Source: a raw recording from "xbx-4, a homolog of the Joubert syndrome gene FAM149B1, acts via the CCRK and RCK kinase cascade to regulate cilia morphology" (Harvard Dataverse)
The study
The authors film GFP-tagged XBX-4 in sensory cilia of live worms, wild type or dyf-18 mutant (DYF-18 is the worm's CCRK kinase), in AWA, amphid and phasmid neurons, to make kymographs and measure particle velocities. All recordings were deposited, including those filed as not moving or discarded; how this one was filed is not stated, so movement should not be assumed.

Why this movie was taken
It is one of the AWA recordings in dyf-18(ok200). It shows a live head, imaged at the cilia of the AWA olfactory neuron. Grey is XBX-4::GFP from a gpa-4-derived AWA promoter (promoter and tag order inferred from the file name); dendrites and tissue autofluorescence may also appear. Single plane, one channel, 133 frames 0.302 s apart (0 to 39.9 s), each the mean of 3 raw frames about 0.1 s apart, which can blur fast motion. Field 512 x 512 px, 0.133 µm per pixel (about 68 µm wide). No stimulus is recorded; age, immobilisation and orientation are unknown. Lightly smoothed, fixed contrast with gamma 0.69, bright spots may clip, no bleach correction. Probably motion-aligned by the authors: shifting black borders and whole-image jumps or rotations can be artefacts.

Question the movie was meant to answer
Where is XBX-4::GFP in AWA cilia of a dyf-18 mutant, and do any particles move along them; if so, in which direction and how fast?

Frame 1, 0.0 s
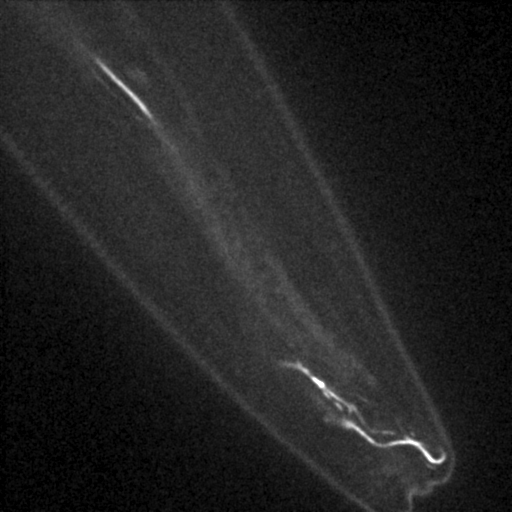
The AWA olfactory neurons, a left-right pair, each send a dendrite toward the nose that ends in a cilium enclosed by glia. From other work, kinesin-2 and dynein move IFT trains outward and back along the axoneme, carrying tubulin and other cargo. DYF-18/CCRK activates the kinase DYF-5, which restrains AWA cilium elongation and promotes branching (PMC9391949); without DYF-18 the normally bushy AWA cilia grow long and lose branches. The recording asks where XBX-4::GFP sits in this mutant and whether any of it travels like IFT cargo.

At this moment XBX-4::GFP fills a thick, wavy filament roughly 16 µm long that bends into a hook at the nose tip, as if it had outgrown its space, fitting the known elongation. Behind it lies a finer process whose shaft carries a bright swelling. Two thin links run between them: a row of beads leading from the swelling toward the filament's rear end, and a distal strand from a fork at the shaft's nose-side end to the filament's middle. They could be branches of one cilium, so branching does not look wholly lost, or the left and right AWA overlapping in this plane. The base could lie at the swelling or at the filament's rear end, which broadens into an out-of-focus haze. The bright stretch about 60–70 µm behind the nose is probably AWA dendrite crossing the focal plane. One frame cannot reveal movement.

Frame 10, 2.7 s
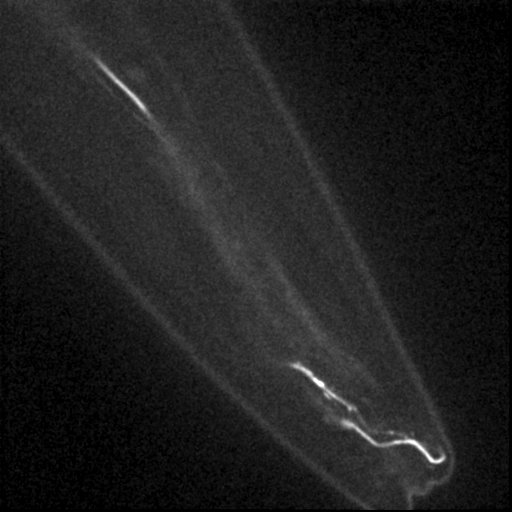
XBX-4::GFP is travelling along these processes as discrete particles, within a more even background of signal. On the side strand a bead slides tailward, from about 3.5 µm to under 2 µm from the swelling by 2.7 s. On the thin distal strand another leaves the filament's middle near 1.2 s and heads tailward at about 0.7 µm/s, and a third sets off along the shaft from its fork toward the swelling. In the thick filament, fainter patches drift the opposite way, toward the nose, at roughly 0.75 µm/s. The swelling itself stays put, so it is a standing pool rather than a train.

In other C. elegans cilia, IFT runs outward at about 0.75–0.8 µm/s in middle segments and 1.2–1.3 µm/s in distal segments, and inward at about 1.1–1.35 µm/s (PMC3112216). The runs near 0.7 µm/s therefore fit kinesin-2 best. Noseward runs in the filament and tailward runs on the side strand diverge at the filament's hazy rear end, which makes that end, rather than the swelling, my better guess for the ciliary base, with both streams going outward. If the finer process belongs to another cilium based farther back, its tailward runs would instead be inward.

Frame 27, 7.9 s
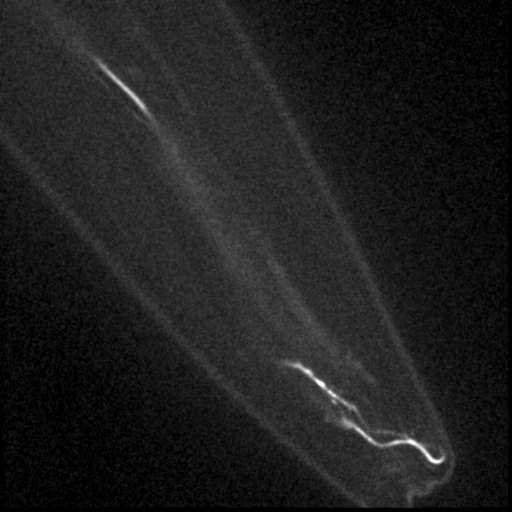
XBX-4::GFP transport continues on every process while the swelling keeps its place. A bead enters the side strand near the filament's rear end at about 4.2 s and moves steadily tailward at 0.64 µm/s; by 7.9 s it lies about 2.7 µm from the swelling. On the shaft, one particle runs from the fork to the swelling between about 3.0 and 6.4 s at 1.2 µm/s, and others follow, giving the beads on the shaft at 7.9 s. The side strand's signal therefore comes and goes because particles pass along it, not because branches are lost or swing through focus.

On the distal strand the bead that left the filament has crossed nearly 3 µm by 5.1 s, still at about 0.7 µm/s, after which the strand looks smoother. In the thick filament a bright patch passes the first bend and goes from there toward the nose between 3.6 and 7.2 s at 0.78 µm/s, so the apparently even label does contain moving trains.

The steady 0.6–0.8 µm/s on the filament and both thin strands resembles outward kinesin-2 transport. The faster shaft runs would suit either an outward distal-segment speed or an inward dynein speed, so their sense depends on where the base is.

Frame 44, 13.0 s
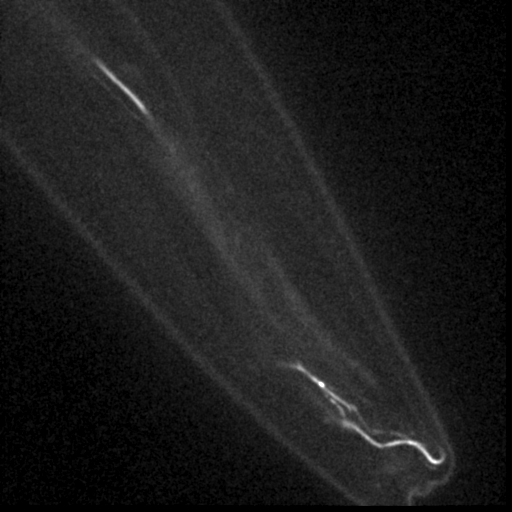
XBX-4::GFP particles now follow one another along the side strand. The bead seen earlier comes within about 1.3 µm of the swelling by 10.0 s, and behind it two or three more enter from the filament's rear end at roughly 0.6 µm/s, filling the strand with a beaded line by 11–13 s. The strand thus looks like a real link carrying traffic between the filament's rear end and the swelling, which favours branches of one cilium over chance overlap.

Another particle moves tailward behind the swelling, from about 2 µm to over 3 µm away between 7.6 and 9.4 s (about 0.7 µm/s), and is then lost. Traffic therefore runs away from the swelling on its tail side, in the same direction as it arrives on the nose side.

The last clear shaft run reaches the swelling near 11 s and the shaft then smooths to 13.0 s, a lull in traffic. The swelling stands out as rounder because the beads beside it have gone; its own signal does not rise. In the filament, patches continue noseward at about 0.7 µm/s, and tailward runs continue on the distal strand at about 0.8 µm/s.

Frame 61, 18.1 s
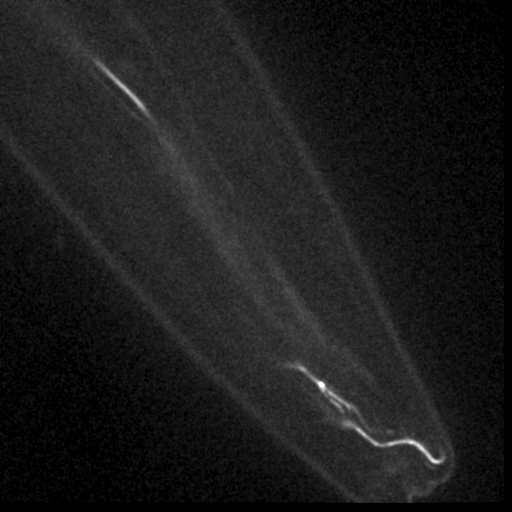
A stream of XBX-4::GFP particles crosses the side strand from the filament's rear end to the swelling, and the spacing between them sets how the strand looks. One group travels the whole 5–6 µm between about 11.4 and 17.6 s at 0.75 µm/s. A gap opens behind it near 14–15 s, a further group fills the strand almost without a break at 16–17 s, and by 18.1 s the next gap leaves the remaining signal close beside the shaft. The apparent breaking of the link is thus traffic, not flexing of the branch.

The shaft's lull ends with a run from the fork at about 15.7 s that reaches the swelling by 18.4 s at about 1.4 µm/s. With arrivals from both sides, the swelling broadens and gains roughly a fifth in signal around 18 s, so at least part of this pool is fed by transport.

The faint spot beside the filament's first bend at 18.1 s lies on the distal strand and belongs to a tailward run there at about 0.85 µm/s. Patches inside the filament still move noseward at about 0.75 µm/s. The streams keep parting at the filament's rear end, as expected if the base lies there.

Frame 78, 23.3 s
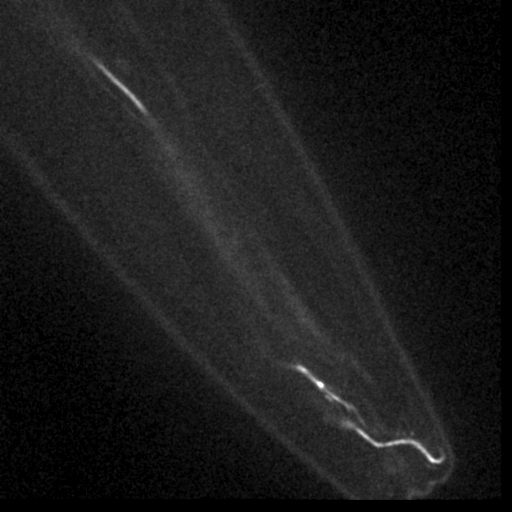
One XBX-4::GFP particle makes a complete run along the shaft. It leaves the fork, about 5 µm on the nose side of the swelling, at 19.0 s and reaches the swelling by about 22.3 s, at a steady 1.2 µm/s in every frame. That speed matches both inward dynein transport and the faster, distal-segment outward transport of other C. elegans cilia, so the direction is certainly tailward but its inward or outward sense is not settled.

At about 19.5–20 s a second spot leaves the swelling on its tail side and moves back at 0.7–0.85 µm/s; it is the bright spot about 3.5 µm behind the swelling at 23.3 s. Particles may therefore pass through the pool or be released from it, though I cannot tell whether the same molecules leave. The swelling itself holds its place.

The stub on the side strand is the end of a group still moving tailward into the swelling. A faint spot on the shaft from 22.3 s appears to go the other way, toward the nose, at about 1.6 µm/s; this is the only hint of two-way traffic so far. In the filament, noseward patches continue at 0.75–0.8 µm/s.

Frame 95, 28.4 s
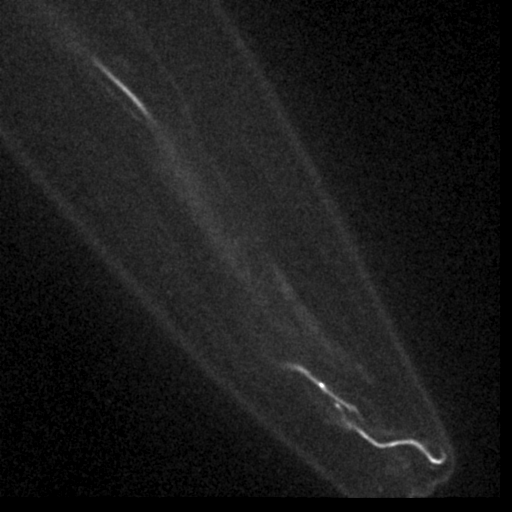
Another bright XBX-4::GFP particle runs the whole shaft, leaving the fork at about 25.4 s and merging with the swelling by 28.4 s at 1.3–1.4 µm/s. The repeat, at nearly the same speed as before, makes the shaft a regular transport track rather than a place where spots happen to come into focus.

The side strand carries its own run. The earlier group closes on the swelling by about 25 s, then a new particle enters from the filament's rear end: it is about 5 µm from the swelling at 25.4–26 s and about 3.5 µm away at 28.4 s, where it is a distinct bead, a steady 0.63 µm/s tailward. If the ciliary base is at the filament's rear end this is outward travel at a kinesin-like pace.

Behind the swelling the rear spot keeps moving tailward and fades into a smooth, tapering end that reaches roughly 1 µm farther back than at 20 s, so it was cargo in transit, not a lasting deposit. On the filament, the spot beyond the first bend at 25.1 s is one point on a noseward run at 0.8 µm/s. The faint noseward spot on the shaft is lost near the fork by 24.5 s, without a successor.

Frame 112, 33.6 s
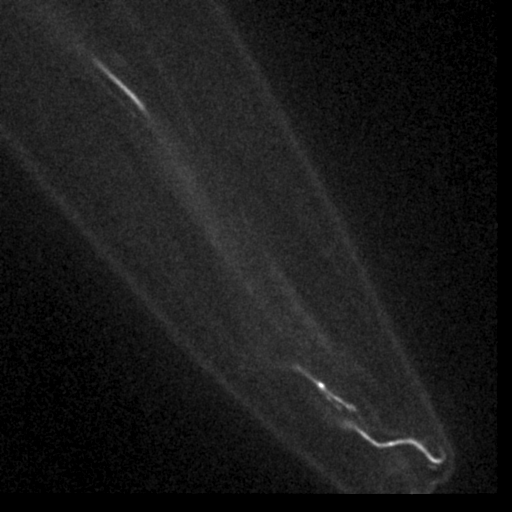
XBX-4::GFP on the side strand continues its tailward run: the bead at about 3.5 µm from the swelling at 28.4 s is 2.9 µm away at 29.3 s and 2.6 µm at 29.9 s, then fades into a thin line before I can see it enter. The signal still present 3–3.5 µm away at 30.8 and 31.7 s comes from later particles behind it, so the run has not stalled.

On the shaft, one particle leaves the fork near 30 s and a brighter one at about 32.3 s, both heading for the swelling at 1.15–1.3 µm/s. A spot recurs at the fork because arriving cargo brightens there before it departs; it may be a brief pause where the distal strand joins the shaft.

The hooked filament also carries traffic: the spot just beyond its first bend at 33.6 s is a particle moving noseward at about 0.85 µm/s, and another follows it nearer the rear end. The swelling stays fixed, and the tail behind it thins and shortens by under 1 µm, probably because little cargo is passing, although focus could contribute. Tailward runs are still detectable on the dimming distal strand up to about 32 s.

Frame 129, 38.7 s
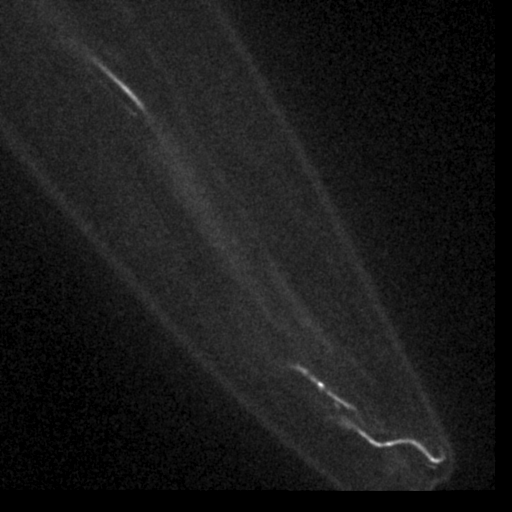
XBX-4::GFP keeps travelling near the end of the recording, although everything is dimmer. The shaft particle that left the fork at 32.3 s reaches the swelling at about 35 s at 1.3 µm/s. Afterwards beads appear behind the swelling and move tailward at roughly 0.5 µm/s, giving the bent, more distinct tail and the bead about 3 µm back by 38.7 s. This sequence again suggests that cargo passes through the swelling or is released from it, though I cannot follow one particle across.

The hooked filament shows successive particles passing the same bend. The one seen there at 33.6 s moves noseward to about 2.5 µm farther on by 36.2 s, while another, about 4 µm behind it at 33.2 s, rounds the bend near 37.5 s and is the spot just beyond it at 38.7 s. The second keeps a steady 0.7 µm/s throughout, so the recurring spot is traffic, not a fixed site.

The swelling keeps its position but is smaller and dimmer by 38.7 s; its signal has fallen at least as far as the filament's, so bleaching explains most of it. A short strand beside the bright dendrite could be the other AWA dendrite or an optical ghost, so the number of cilia in view remains open.

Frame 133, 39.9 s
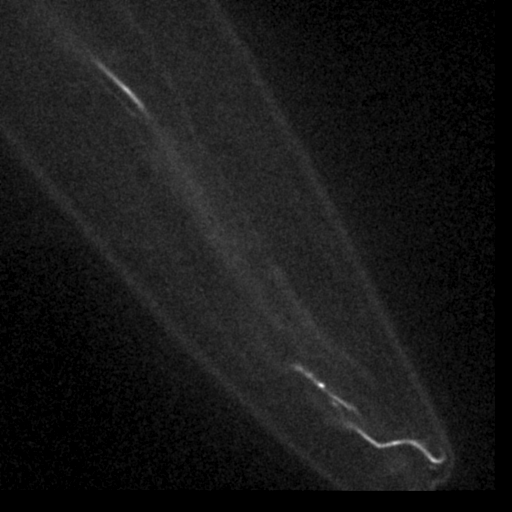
XBX-4::GFP is still moving when the recording ends. On the hooked filament, the spot beyond the first bend advances about 1 µm toward the nose in the last 1.2 s, the continuation of a run that kept about 0.7 µm/s over the preceding 5 s. Beside the shaft a bead moves tailward along the side strand at about 0.6 µm/s and ends roughly 3 µm from the swelling. The swelling holds its place and remains a standing pool.

Over 40 s, XBX-4 clearly enters the cilium and moves along it without DYF-18. Movement is strongly one-way on each part: noseward in the filament at 0.7–0.85 µm/s, tailward on the two thin strands mostly at 0.6–0.85 µm/s, and tailward on the shaft at about 1.2–1.4 µm/s. The filament and thin-strand speeds fit outward kinesin-2 transport, and the streams diverge at the filament's rear end, so I favour outward flow from a base there into one nose-directed and several tail-directed branches. Inward, dynein-driven runs on the finer process remain possible if it has a separate base farther back. Without wild type here I cannot attribute the pattern to loss of DYF-18.

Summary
AWA olfactory neurons sense odours through cilia at the nose. From other work, kinesin-2 and dynein drive IFT along these cilia, and DYF-18/CCRK activates DYF-5, which limits AWA cilium elongation and promotes branching (PMC9391949). Here XBX-4::GFP fills a hooked filament about 16 µm long and a finer process with a bright, fixed swelling. Two thin strands link them, so they are probably branches of one cilium, although two overlapping cilia remain possible.

Throughout the 40 s, XBX-4::GFP travels as particles on all these parts. In the filament they go toward the nose. On the side strand they go tailward from the filament's rear end to the swelling. On the distal strand they go tailward from the filament's middle, and on the shaft from the fork to the swelling (for example 19.0–22.3, 25.4–28.4 and 32.3–35.0 s). Others leave the swelling tailward (from about 19.5 s). Side strands seem to break and rejoin because groups of particles and gaps pass along them (16–18 s). The whole label fades to roughly half, probably by bleaching.

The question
The movie answers both parts, except for the inward or outward sense of some runs. Without DYF-18, XBX-4::GFP still enters AWA cilia, filling the filament and finer branches and pooling in the swelling; signal in the probable dendrite, 60–70 µm behind the nose, shows some outside cilia.

Particles do move. Typical speeds are 0.75–0.8 µm/s noseward in the filament, 0.8 µm/s tailward on the distal strand, 0.6–0.75 µm/s tailward for most side-strand runs, and 1.2–1.3 µm/s tailward on the shaft. Tail runs are more variable, about 0.4–1.3 µm/s. Reversals are at most rare: one faint noseward spot on the shaft at 22.3–24.5 s. Known speeds are about 0.75–0.8 µm/s outward in middle segments, 1.2–1.3 µm/s outward in distal segments and 1.1–1.35 µm/s inward (PMC3112216). The filament runs are therefore probably outward. The tailward runs are probably outward too, from a base at the filament's hazy rear end, but nothing marks the base. One recording cannot show what DYF-18 loss changed.

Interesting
1. Noseward and tailward streams part at the filament's rear end, not at the swelling. A base there, with branches curling back toward the tail, would make nearly all visible traffic outward. Confidence in the directions is high, in the base moderate. A second dyf-18 recording also shows repeated tailward runs on a thin process, at about 0.9–1.3 µm/s. A transition-zone marker would decide it.

2. Tailward particles go at about 0.8 µm/s on the distal strand but 1.2–1.3 µm/s on the shaft. This could be a change from both kinesin-2 motors to OSM-3 alone, or dynein carrying cargo inward; AWA lacks clearly demarcated middle and distal segments (PMC9391949). In AWA of other strains, OSM-6 movement was seen only very rarely in thin branches (PMC11593760), so the busy fine strands here are notable. Confidence in the speed difference is high, in its cause low. Imaging KAP-1 and OSM-3 with XBX-4 would separate these.

3. The swelling is a fixed pool on a moving track: particles arrive from the shaft and side strand, its signal rises about a fifth near 18 s, and spots leave on its tail side. It could be a pause site, a branch junction or a store near a tip. It fades at least as much as the filament, so this movie gives no sign of selective retention. Confidence in a fixed pool is high, in passage through it moderate. FRAP or photoconversion would measure exchange.

